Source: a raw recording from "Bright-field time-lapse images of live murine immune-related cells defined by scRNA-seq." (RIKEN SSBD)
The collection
Single live mouse cells were filmed in bright field (Nikon Ti2-E, inverted, 20x objective), then isolated by an automated cell picker and profiled by single-cell RNA sequencing, which gave each cell its type. One set covers three cell lines; the other, which includes this movie, covers primary peripheral blood mononuclear cells (CD4+ T, CD8+ T and B cells).

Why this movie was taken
It is one of many recordings pairing a cell's appearance over time with its sequencing-defined type, and was not chosen for any event. The cell is recorded as a primary CD8+ T cell. No treatment or stimulus is recorded; medium, temperature and substrate are unknown. Greyscale shows optical contrast in one focal plane and depends on focus; there is no fluorescent marker. There are 30 frames, 1 min apart, from 0 to 29 min. The field is a 32 x 32 µm crop, enlarged 4x to 0.08 µm per pixel, with fixed contrast and no frames dropped or averaged. The crop appears re-centred on the cell in each frame (inferred), so travel across the dish cannot be read. Any other cell in view is of unknown type.

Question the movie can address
What do the cell's outline, surface and internal texture look like over 29 min, and do they change?

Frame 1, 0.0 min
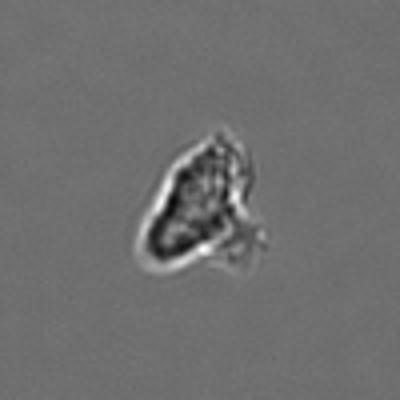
This CD8+ T cell is already polarised, with a compact body and a thin protrusion spread to one side, rather than resting as a sphere. A circulating CD8+ T cell is mostly nucleus, wrapped in a thin rim of cytoplasm holding mitochondria, a few vesicles and a cortex of actin and myosin under the membrane. In other work, when such cells crawl, Arp2/3-branched actin pushes out flat lamellipodia at the front (PMC7028084), while myosin II squeezes the rear, sometimes into a uropod; this lets them scan other cells for antigen.

Here the body is an elongated wedge about 12 µm long, with a thick, smooth, rounded end whose strong refractive edge suggests a tense cortex. From one flank extends a faint, ruffled fan a few micrometres wide, low in contrast because it is thin and probably free of organelles; a second thin fringe borders the narrow end. The fan is probably an actin-driven lamellipodium, though a bleb or attached debris could look similar in one frame. The mottled interior mixes nucleus and organelles that cannot be separated without a label.

With no recorded stimulus, the movie tests whether this asymmetry persists or is remodelled; a single frame cannot show which end leads or whether the cell travels.

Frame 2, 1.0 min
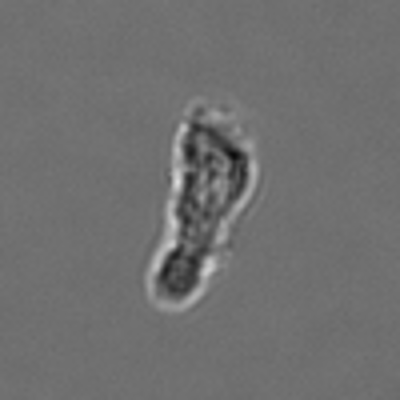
The CD8+ T cell has reorganised along a single axis within a minute, stretching from a wedge about 12 µm long to a club of roughly 17 µm, and it has crawled. Measured against the fixed background of the dish, its thin-fringed end advanced about 7 µm and the opposite end about 3 µm, so the stretch came mainly from the front. The side fan has almost gone, leaving only a small irregular remnant beside the waist, while the fringe at the formerly narrow end now caps a broadened body. Rapid loss favours a live protrusion over stuck debris, and the cell did not follow the fan.

The trailing end has narrowed into a smooth, rounded knob behind a waist about 4 µm wide, resembling a uropod. In other motile T cells, Rac-driven actin assembly extends the lamellipodium while Rho signalling and myosin II serve the rear (PMC2808253). Here that is probable but unlabelled. The mottled interior extends through the wider front, so the nucleus probably lies there, though its border is unclear.

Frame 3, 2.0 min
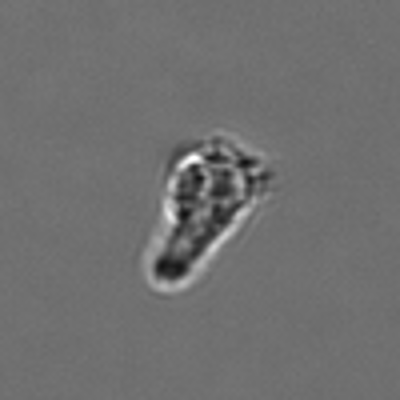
The CD8+ T cell has kept crawling on the axis it chose a minute ago, covering about 6 µm, while shortening along it from roughly 17 µm to 13-14 µm and broadening its front to about 8 µm. Against the fixed background the rear moved up about 7 µm and the front only about 4 µm, so the cell shortened because its tail caught up, not because its front withdrew. The waist and the last remnant of the side fan are gone, and the knob now continues into a smooth, tapering tail with a dark tip. This fits myosin II drawing in a uropod-like rear.

The front edge now carries a thin, irregular fringe with small, dark projections, biased toward the flank that held the earlier fan. Actin is probably ruffling or extending locally there, perhaps beginning a turn.

Behind it, a rounded, partitioned region about 6 µm across has become distinct. It may be an indented nucleus, supporting its suggested forward position, but membrane folds, vacuoles or a focus shift could also create these partitions.

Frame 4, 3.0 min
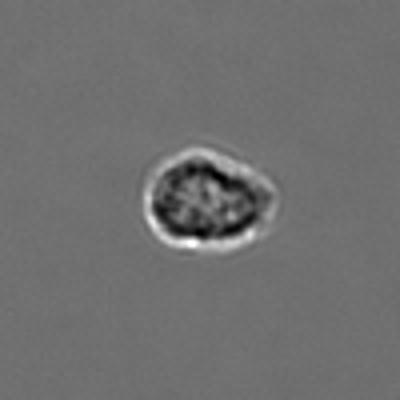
The CD8+ T cell has stopped and largely collapsed its front-rear polarity within a minute, drawing its tail and ruffled front into a compact ovoid about 10-11 by 8 µm. Its centre moved only about 1 µm over the dish, after about 6 µm in each of the two minutes before. In other T cells changing direction, the cell slows, its lamellipodium retracts and asymmetry is lost briefly before being rebuilt along another axis (PMC8173256). That is probable here, although a loosely attached cell tipping partly end-on would also look shorter.

Some asymmetry survives: one end tapers to a blunt point with a pale, thin cap, on the side where the projections were concentrated. The long axis has therefore swung well away from the old one, which fits the suggested turn, but the cap may be only the remnant of the withdrawn fringe.

The partitioned region has given way to diffuse mottling, so it was not a stable compartment seen from every view; rounding thickens the cell and shifts the focal slice, leaving the nuclear position unresolved.

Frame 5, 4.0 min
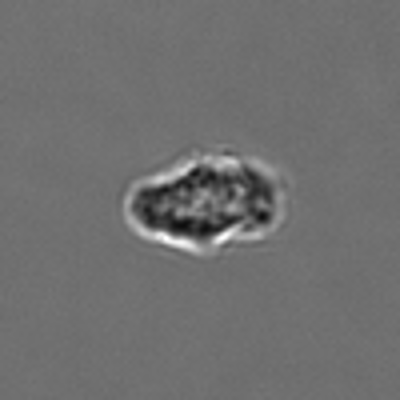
The CD8+ T cell is repolarising and crawling along the axis it swung to a minute ago, lengthening from about 11 to 13 µm. Against the fixed background its centre moved about 4 µm toward the capped end, roughly 75 degrees from its heading before the pause, with the front advancing about 5 µm and the rear about 3 µm. The blunt point with the pale cap has filled out into a broad, rounded lobe, while the opposite end has narrowed into a smooth taper. The cap was therefore on the side of a new front, and the rounding looks like a brief pause in a turn.

Probably, renewed actin growth, or cytoplasm pushed forward by myosin II contraction, is expanding the lobe while the cortex draws in the rear. The lobe now contains mottled material and a compact dark spot, perhaps an organelle or vesicle, so it is more than a thin lamella. A sharp notch separates it from the body on one flank, either a local cortical constriction or a membrane fold, and small irregular projections on the other flank suggest weaker ruffling there. The nucleus remains indistinct.

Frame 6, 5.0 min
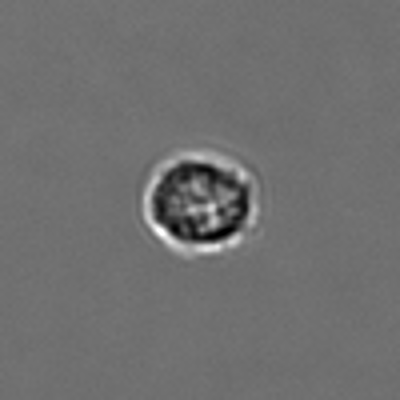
The CD8+ T cell has stopped again and rounded up more completely than at 3 min, going from about 13 µm long to roughly 9 by 8.5 µm. Both the broad lobe and the opposite taper have been absorbed, and the notch is gone. Against the fixed background the centre hardly moved, because the front drew back about 1 µm while the rear came in about 2 µm, so the advance seen at 4 min has paused.

Loss of both ends within a minute suggests that branched actin stopped supporting the lobe while myosin II tension evened out around the cortex. Detachment and tipping end-on remain an alternative. The disappearance of the notch shows that it was a transient constriction or fold. A slight corner and uneven rim persist on the former lobe side, perhaps residual ruffling.

The interior now shows coarser pale and dark patches, probably because organelles and nucleus overlap in a thicker cell, although focus could contribute.

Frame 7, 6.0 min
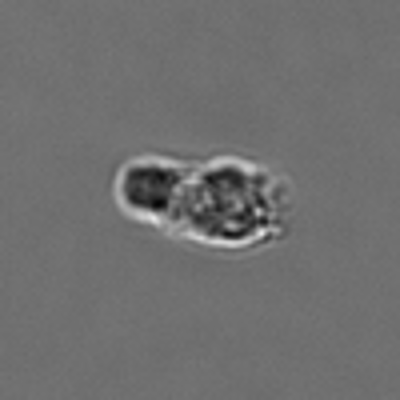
The CD8+ T cell has repolarised within a minute, stretching from a near-sphere about 9 µm across to roughly 14 µm long, and it is crawling again on nearly the heading it had before rounding. Its centre moved about 5 µm over the dish, with the front advancing about 7 µm and the rear about 3 µm, so the rounding at 5 min was a pause rather than lasting loss of motile behaviour. A thin, irregular fringe with small projections has formed on the leading side, which had kept the corner and uneven rim, and the trailing end is a smooth, rounded knob. That side probably kept some local bias towards actin assembly while the cell was round.

Branched actin is probably ruffling the fringe while myosin II narrows the cell behind the main body, recreating the club form of 1 min. The knob stands on ground the round cell occupied while the body lies mostly ahead, so it is the rear, probably a uropod. Its texture is more uniform than the mottled body, suggesting different contents. Whether the pale boundary between them marks a nuclear edge, a membrane fold or the constriction itself is unresolved.

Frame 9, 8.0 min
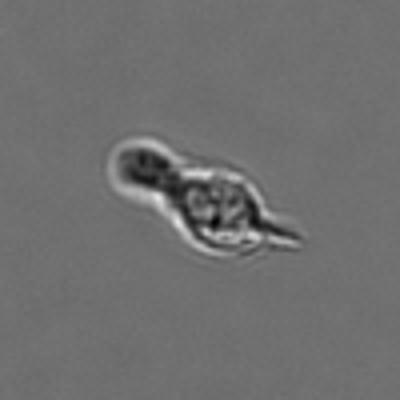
The CD8+ T cell kept crawling with its ruffled end in front, about 6 µm in the first minute and 5 µm in the second, as it smoothed that end, then drew out a thin spike there and pinched its middle. At 7 min the fringe and small projections had been replaced by a smooth-edged, broad lobe, with the cell still a club about 12-13 µm long. By 8 min it spans about 17 µm, including a straight, tapering spike roughly 4 µm long, and a neck separates the knob from a rounded body.

The spike reaches onto ground ahead of where the front stood at 7 min, so it is probably a new actin-based protrusion rather than a tether stretched from an old attachment. The knob follows behind, which fits a uropod; its softer, wider halo suggests it may sit at a different height, as raised uropods do in other T cells.

Myosin II probably narrows the neck. The partitioned, roughly 6 µm region seen at 2 min reappears in the body, making an indented nucleus there more plausible, though folds or focus remain possible.

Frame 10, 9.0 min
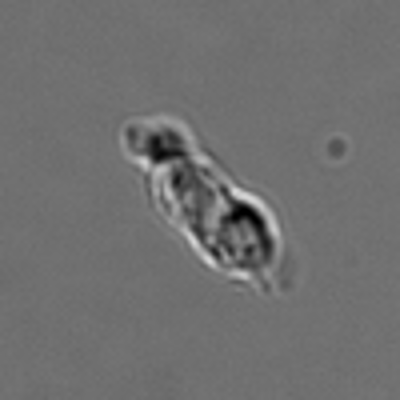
The CD8+ T cell has made its fastest move so far, about 12 µm in a minute, with the spiked end leading and the knob trailing. Front and rear both advanced 11-12 µm over the dish, so this was travel and not merely stretching. The ground under the earlier spike is now beneath the body, and the short process about 2 µm long at the tip lies on new ground; the spike was therefore overrun, withdrawn or rebuilt rather than left anchored. In lymph nodes T cells average more than 10 µm per minute (PMC4865483), so active crawling can explain the speed, though some passive carriage is not excluded.

The main body has lengthened from about 8 to 13 µm, with its contents spread along the axis rather than gathered behind the neck. The knob persists behind a sharp constriction but has become bent and two-lobed, with a bud about 2 µm wide, probably local bulging under pressure or folding of a flexible uropod.

The partitioned region has broken up into a paler middle with lengthwise folds and a rounded lobe with a thick dark rim near the spike. The nucleus may have deformed or shifted toward that lobe, but surface folds and changing thickness could produce the same pattern.

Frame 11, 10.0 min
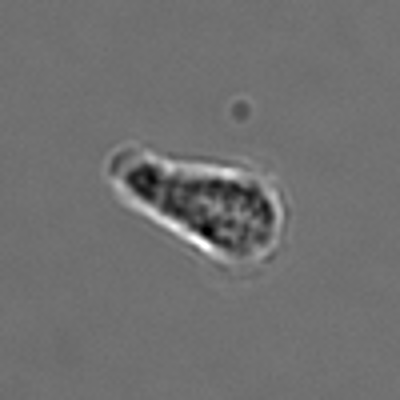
The CD8+ T cell has crawled about 8 µm broad end first while simplifying into a smooth teardrop, shortening from roughly 18 to 15-16 µm as its broad end widened from about 6 to 7-8 µm. Its rear advanced about 8 µm and its front about 6 µm, so the cell shortened because the rear caught up. The spike is gone, and the neck has opened so that the knob now merges into a taper. This fits contractile tension relaxing at the neck while myosin II draws in the rear, probably pushing contents toward the broad end. A pale, smooth cap 2-3 µm wide remains at the narrow tip, either a bleb or the knob's remnant.

A small particle nearby keeps its place relative to the fixed background while the cell moves past it, so it is not being swept along by flow. It is a landmark showing that the cell itself moved and that the knob is at its rear.

The interior is evenly mottled again, so the folds and dark-rimmed lobe at 9 min were transient and poor evidence for where the nucleus lay.

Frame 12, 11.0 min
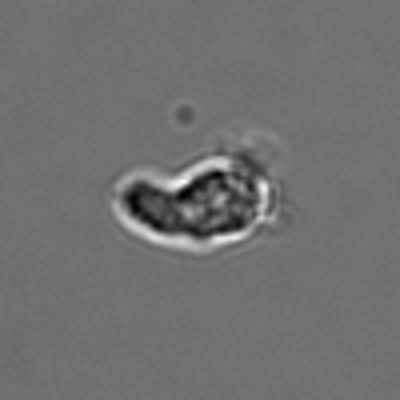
The CD8+ T cell has put out a thin, ruffled fan from one shoulder of its broad end, reaching roughly 2-3 µm beyond the body, where the edge was smooth a minute ago. Branched actin is probably driving this lamellipodium. Small projections beside it suggest that assembly covers much of this end. The cell has crawled another 4-5 µm past the nearby particle, which stays fixed on the background, and again the broad end leads, so the fan is a protrusion of the true front.

The body has shortened from about 15-16 to 13 µm and bent, with a concave waist on the fan's flank, perhaps as the front steers that way while myosin II draws in the rear. The heading has already swung about 25 degrees toward that flank. The pale cap has gone, leaving a rounded, uropod-like end whose more even texture differs from the mottled front. This again hints that the nucleus lies forward, though its border remains invisible.

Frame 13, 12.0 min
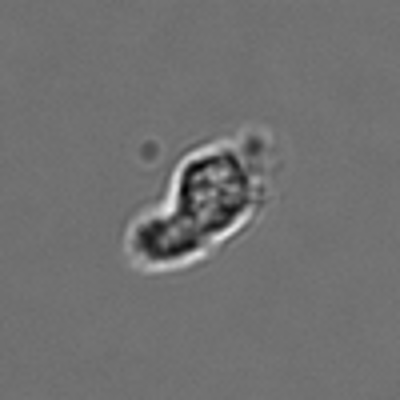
The CD8+ T cell has turned toward the shoulder that put out the fan, swinging both its axis and its direction of travel by roughly 35-40 degrees while staying about 13 µm long. It crawled about 4 µm over the dish, and its body now covers much of the ground where the fan lay. Branched actin there probably steered the cell, with the rear following.

The broad fan has shrunk to a faint fringe and small projections. Ahead of it sits a compact dark spot about 1.5 µm across. No matching object lay at the corresponding position on the dish a minute ago, which favours a thickened ruffle or small bleb, though a drifting particle remains possible.

The waist is now indented on both flanks, probably by myosin II contraction, separating a coarsely partitioned front from the uropod-like rear. That rear now contains pale patches too, so its even texture at 11 min was weak evidence for a forward nucleus.

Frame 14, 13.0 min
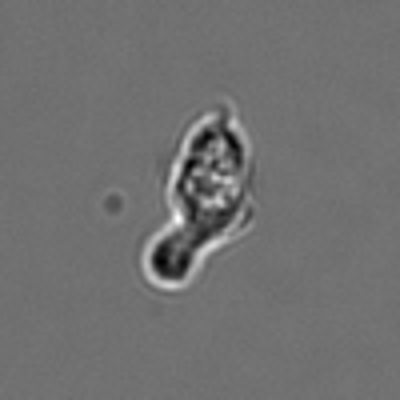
The CD8+ T cell has turned further toward the side where the dark spot lay, swinging its front by about 30 degrees and stretching from 13 to roughly 15 µm. It crawled about 5 µm, broad end first. The fixed particle lies behind it on a path that bends with the cell's own axis, as steering by the front would give.

The front advanced slightly more than the rear, which explains the stretching. The spot is gone, and its place on the dish is now under the body; the cell may have absorbed a ruffle or bleb, or covered a particle. A small nub now tips the front, probably a new actin protrusion. A thin fold on the flank lies where the old fringe was on the dish, suggesting a lamellipodium left behind by the turn.

Myosin II has probably tightened the neck, leaving a rounder, darker uropod-like knob. The coarse, pale-flecked texture remains in front of it, but shows no nuclear border.

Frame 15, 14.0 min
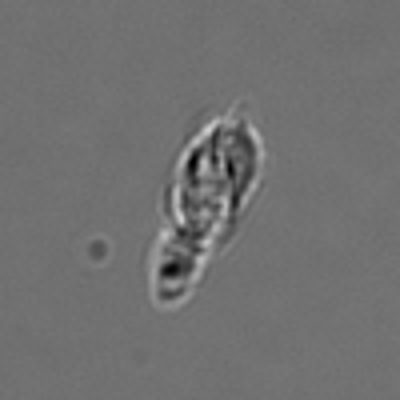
The CD8+ T cell keeps crawling broad end first, but its neck has opened and its body has straightened into a flatter, more even strap about 16 µm long. It moved about 4 µm almost exactly along its own axis, with the front advancing about 4 µm and the rear about 3 µm. The particle and a second, fainter speck behind the cell both keep their places on the background, so neither is carried by flow.

The tip nub has given way to a thin spike, probably actin-based. Beside it, one front shoulder bulges as a smooth, greyer lobe, probably thin, organelle-poor cytoplasm. The earlier flank fold has faded to a flap near its old dish position, supporting a lamellipodium left behind.

The knob has lost its strong rim and gained crosswise bands, suggesting myosin II tension there eased and the membrane wrinkled or flattened. The particle looks similarly focused, so a large focus shift is less likely. Lengthwise streaks outline an inner compartment, but they could be folds rather than the nucleus.

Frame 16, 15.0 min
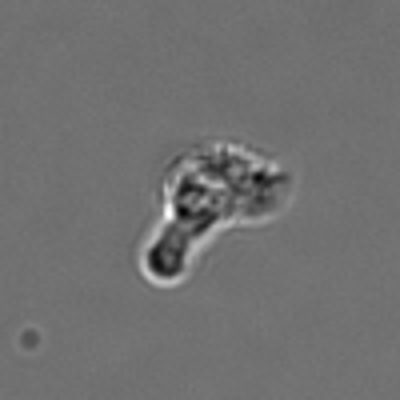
The CD8+ T cell is turning toward its greyer front shoulder, so that thin lobe, rather than the spike, has probably seeded the new front. The body now bends about 50-60 degrees ahead of its tail and ends in a wide, low-contrast lamella with a smooth outer rim. Branched actin probably drives this spreading, while dark streaks and an uneven flank suggest ruffling or folding.

The cell moved about 9 µm over the dish this minute, roughly double the previous step, with the rear advancing slightly more (about 10 µm) than the front (about 8 µm). Its heading swung nearly 20 degrees toward the lobe. The particle again stays fixed on the background, so it has not drifted.

The spike is gone, and its base would now lie near a sharp, bright notch where the tail begins, suggesting that the body passed through that point. The tail has narrowed to 3-4 µm and its rounded knob has regained a strong rim, so any easing of myosin II tension at 14 min was brief. The partitioned interior lies ahead of the tail, consistent with a forward nucleus but still without a clear border.

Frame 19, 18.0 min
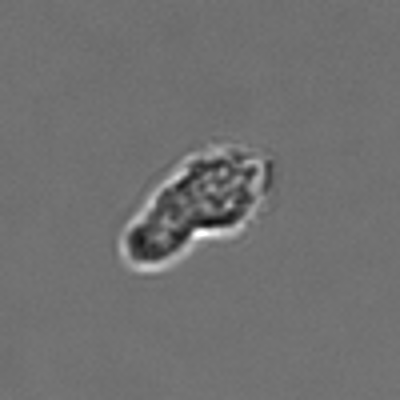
The CD8+ T cell kept its front-rear polarity and kept crawling at about 4 µm per minute, taking only part of the turn suggested by the thin lobe it had spread to one side. By 16 min the lobe had largely gone, the bend had straightened, and a pale, folded extension had formed nearer the tail's axis. The direction of travel settled about 20-25 degrees from its heading before the lobe, on the lobe's side, well short of the 50-60 degree bend.

At 17 min the neck opened, leaving a strap about 12 µm long with a ragged fringe some 2 µm deep at its tip. Branched actin probably moved to this site while myosin II tension at the neck eased, merging the knob with the body. By 18 min the fringe had shrunk to a thin rim, the axis had swung about 25 degrees back toward the abandoned lobe's side, and a notch indented that flank, probably from renewed local contraction. The path itself varied by less than 20 degrees, so these swings of the body largely averaged out.

Mottling fills both ends, giving no nuclear border.

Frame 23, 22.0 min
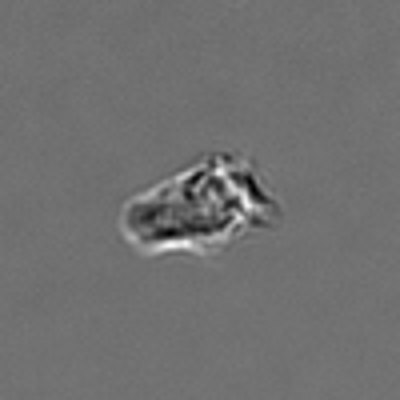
The CD8+ T cell crawled on, stalled and repolarised, turning its axis by roughly 30-40 degrees toward the flank notched at 18 min. It covered about 4 µm in the first minute, stretching to about 16 µm at 19 min, with a narrow neck, streaky projections at the front and a pale fold along one flank. By 20 min it had moved another 3-4 µm on the same heading; the neck had widened and a thin, ragged fan 2-3 µm deep spread from the tip, probably branched actin ruffling while myosin II relaxed at the neck.

The stall came next: by 21 min the fan and tail were drawn into a bean about 10-11 by 8 µm, and the cell's centre moved only about 1 µm. A small point at its front corner and a folded flap on the concave flank survived.

By 22 min a wide, creased lamella had spread from that corner's side, with a tapered rear behind, and the cell travelled about 4 µm on a heading swung about 30 degrees. As at 5-6 min, the cell probably kept a local bias for actin assembly through the pause. The rear's weaker rim may mean it is flatter. Sharp folds at the front hide any nuclear border.

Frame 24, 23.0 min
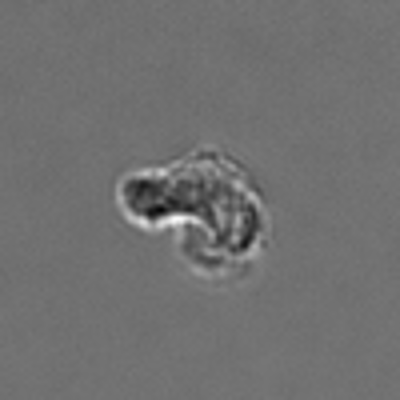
The CD8+ T cell has bent sharply without first collapsing: its front half now curves 60-70 degrees away from its rear, toward the concave flank, as the whole cell moves about 4 µm with its heading swung by about 35 degrees that way. The wide, creased lamella of 22 min is gone, and a smooth, thin lobe about 5 µm wide has spread from the inner side of the bend. Its faint contrast suggests little but cytoplasm, so branched actin or pressure could be driving it. A narrow double-edged fringe along the outer flank, near the old lamella's upper corner, may be that lamella's remnant or a weak competing protrusion.

The rear has regained a strong rim and become a rounded knob about 4 µm wide, so any flattening at 22 min was brief; myosin II has probably tightened its cortex. This resembles 15 min, when a side lobe formed and only part of the turn was taken, so how far the cell will turn is not assured, although the mottled body is curving the same way. Long pale streaks follow the bend, probably folds or squeezed contents, and still define no nucleus.

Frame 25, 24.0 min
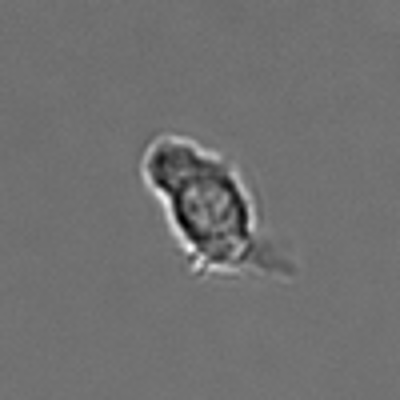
The CD8+ T cell has carried its body through the turn: the sharp bend has straightened into a club about 13 µm long, with its overall axis now about 60 degrees down the direction the front had curved. It crawled between 3 and 4 µm, and its path bent a further 25 degrees or so the same way, so the turn was taken up by travel as well as shape, although the thin inner lobe that accompanied it is gone. Myosin II probably pulled the rear into line, leaving the rounded, uropod-like knob behind a shallow neck.

At the front, a faint wedge reaches about 4 µm from the outer corner, with a small knobbly projection at the opposite corner. The wedge lies on ground beyond the cell's outline of a minute ago, so it is probably a new actin-driven lamella rather than a thin sheet left behind.

Ahead of the neck, an oval region about 5 µm across shows a nearly closed dark border and pale, spotted contents. This is among the best nuclear candidates so far, although its sides coincide with the refractive cell edge.

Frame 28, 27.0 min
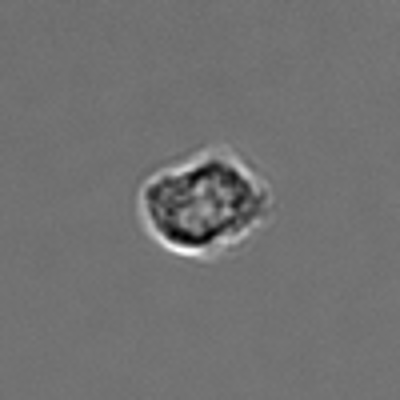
The CD8+ T cell collapsed its polarity twice in three minutes, briefly rebuilding it and moving on in between. By 25 min it had rounded from about 13 to 9-10 µm long and stood still, its centre moving less than 1 µm; the faint wedge had withdrawn, leaving small tufts at the two front corners. By 26 min it had crawled about 4 µm and its body covered the ground the wedge had reached. A knob about 3.5 µm wide had re-formed at the old rear behind a sharp neck, suggesting that myosin II or its regulators kept a rear bias through the pause. The body ahead had a weaker outer rim and coarse, high-contrast patches, consistent with flattening and folding, or a focus change.

At 27 min the knob is absorbed again into an ovoid about 10 by 7 µm, its axis swung by very roughly 70 degrees and its travel slowed to under 2 µm. A ragged fringe edges the side that kept a tuft, probably residual actin ruffling and perhaps the next front, while the opposite edge is smooth.

The oval singled out at 24 min broke into patches by 26 min, and the dark border now follows the cell edge, so it was weaker nuclear evidence than suggested.

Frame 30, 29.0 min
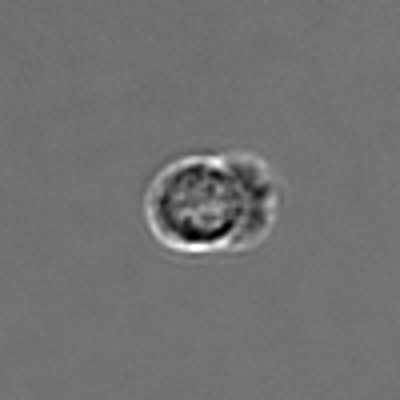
The CD8+ T cell stayed compact and nearly stationary through its latest pause, then formed a broad protrusion on the side that had kept the ragged fringe. At 28 min it was a rounded cell about 10 by 9 µm, having moved less than 2 µm, with thin, layered edges on that side and a reversed-contrast crescent along one flank, probably because that part tilted or folded to another height. By 29 min a low-contrast, two-lobed cap about 3 µm deep and 7 µm wide covers the fringe side, supporting the 27 min suggestion of a next front. Its outer edge lies only 1-2 µm beyond the layered edges of a minute before, and the cell's rear has barely moved, so the cap partly remodels existing thin membrane and has not yet carried the body forward. Branched actin probably spreads it, although its smooth outline also fits paired blebs.

The rest is a smooth, rounded body without a tail or neck, so myosin II has not visibly rebuilt a uropod. A nearly closed ring about 6 µm across crosses the cell interior where it meets the cap, making it a better nuclear candidate than the 24 min oval, but it could simply mark where thick body meets thin lobe. The movie ends before either reading can be tested, with the cell still remodelling from minute to minute.

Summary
This CD8+ T cell crawled across the dish while repeatedly building, collapsing and rebuilding front-rear polarity. Measured against the fixed background, it followed a winding path of about 120 µm and ended about 90 µm from its start, averaging about 4 µm per minute. It led with its fringed or broad end and trailed a smooth, uropod-like knob whenever one was present. In other T cells, branched actin extends the front while myosin II contracts the rear; both are inferred here. The side fan present at 0 min was nearly gone by 1 min, as the cell became a 17 µm club. It compacted at 3 min, turned, rounded to about 9 µm at 5 min, then repolarised by 6 min. From 6 to 20 min it was mostly elongated and moved every minute, fastest at 8-9 min (about 12 µm). It compacted at 21 min, turned sharply at 22-24 min, rounded at 25 min, briefly regained a knob at 26 min and compacted again at 27-28 min. At 29 min a two-lobed cap had spread from a rounded, nearly stationary body.

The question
The movie answers this clearly for outline and surface, but only partly for internal texture. The outline changed nearly every minute, between compact forms about 9-11 µm long (3, 5, 21, 25, 27-28 min) and clubs or straps up to about 18 µm (1, 8-9, 14, 19 min). Shape and travel went together: the cell moved less than 2 µm in the minutes that ended compact, and about 3.5-12 µm in the others before the final pause. The surface was typically smooth at the rear but fringed, spiked or lobed at the front (6, 8, 11, 17, 20, 29 min). The interior remained mottled, with passing partitions, streaks and rings (2, 8, 14, 24, 29 min). Cell thickness, folding and focus could all alter that texture, so the movie establishes no nuclear border or organelle identities, nor any real change in contents.

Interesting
1. The cell may remember its front through rounding. After the pauses at 5 and 25 min it resumed within about 15 degrees of its earlier heading; after 21 min it turned about 30 degrees, and after 3 min about 75 degrees, toward the side that had kept a cap. A corner, point or tuft at 5, 21 and 27-28 min preceded protrusion from the same side. In other T cells, changes of direction involve slowing, lamellipodium retraction and repolarisation on a new axis (PMC8173256), and spontaneous pauses coincide with calcium signals (PMC5747518). Confidence is moderate, from few pauses in one cell. Imaging F-actin, active Rac and calcium at 5-second intervals would test it.

2. Side protrusions bias turning without fixing it. Ruffles at 2 min and the fan at 11 min preceded turns to their side, and the 23 min lobe accompanied one; the 15 min lobe, which bent the body 50-60 degrees, was followed by a lasting change of only 20-25 degrees, and the 0 min side fan was not followed. Turning may also depend on rear alignment or adhesion. Confidence is low from five events; tracking actin, myosin II and substrate contacts across many cells would test it.

3. The cell is motile without a recorded stimulus. A nearby particle stayed fixed on the background at 9-15 min while the cell crawled past, so flow did not carry both. In several sister recordings round cells slide steadily, mostly in one shared direction, so some passive carriage is possible; but this cell followed its own axis, travelled across or against that direction at 0-2 and 11-20 min, and almost stopped when round at 5 and 25 min. Travel is well supported, its trigger unknown: basal motility or a response to handling or substrate. Comparing substrates and chemokine-free medium would test it.

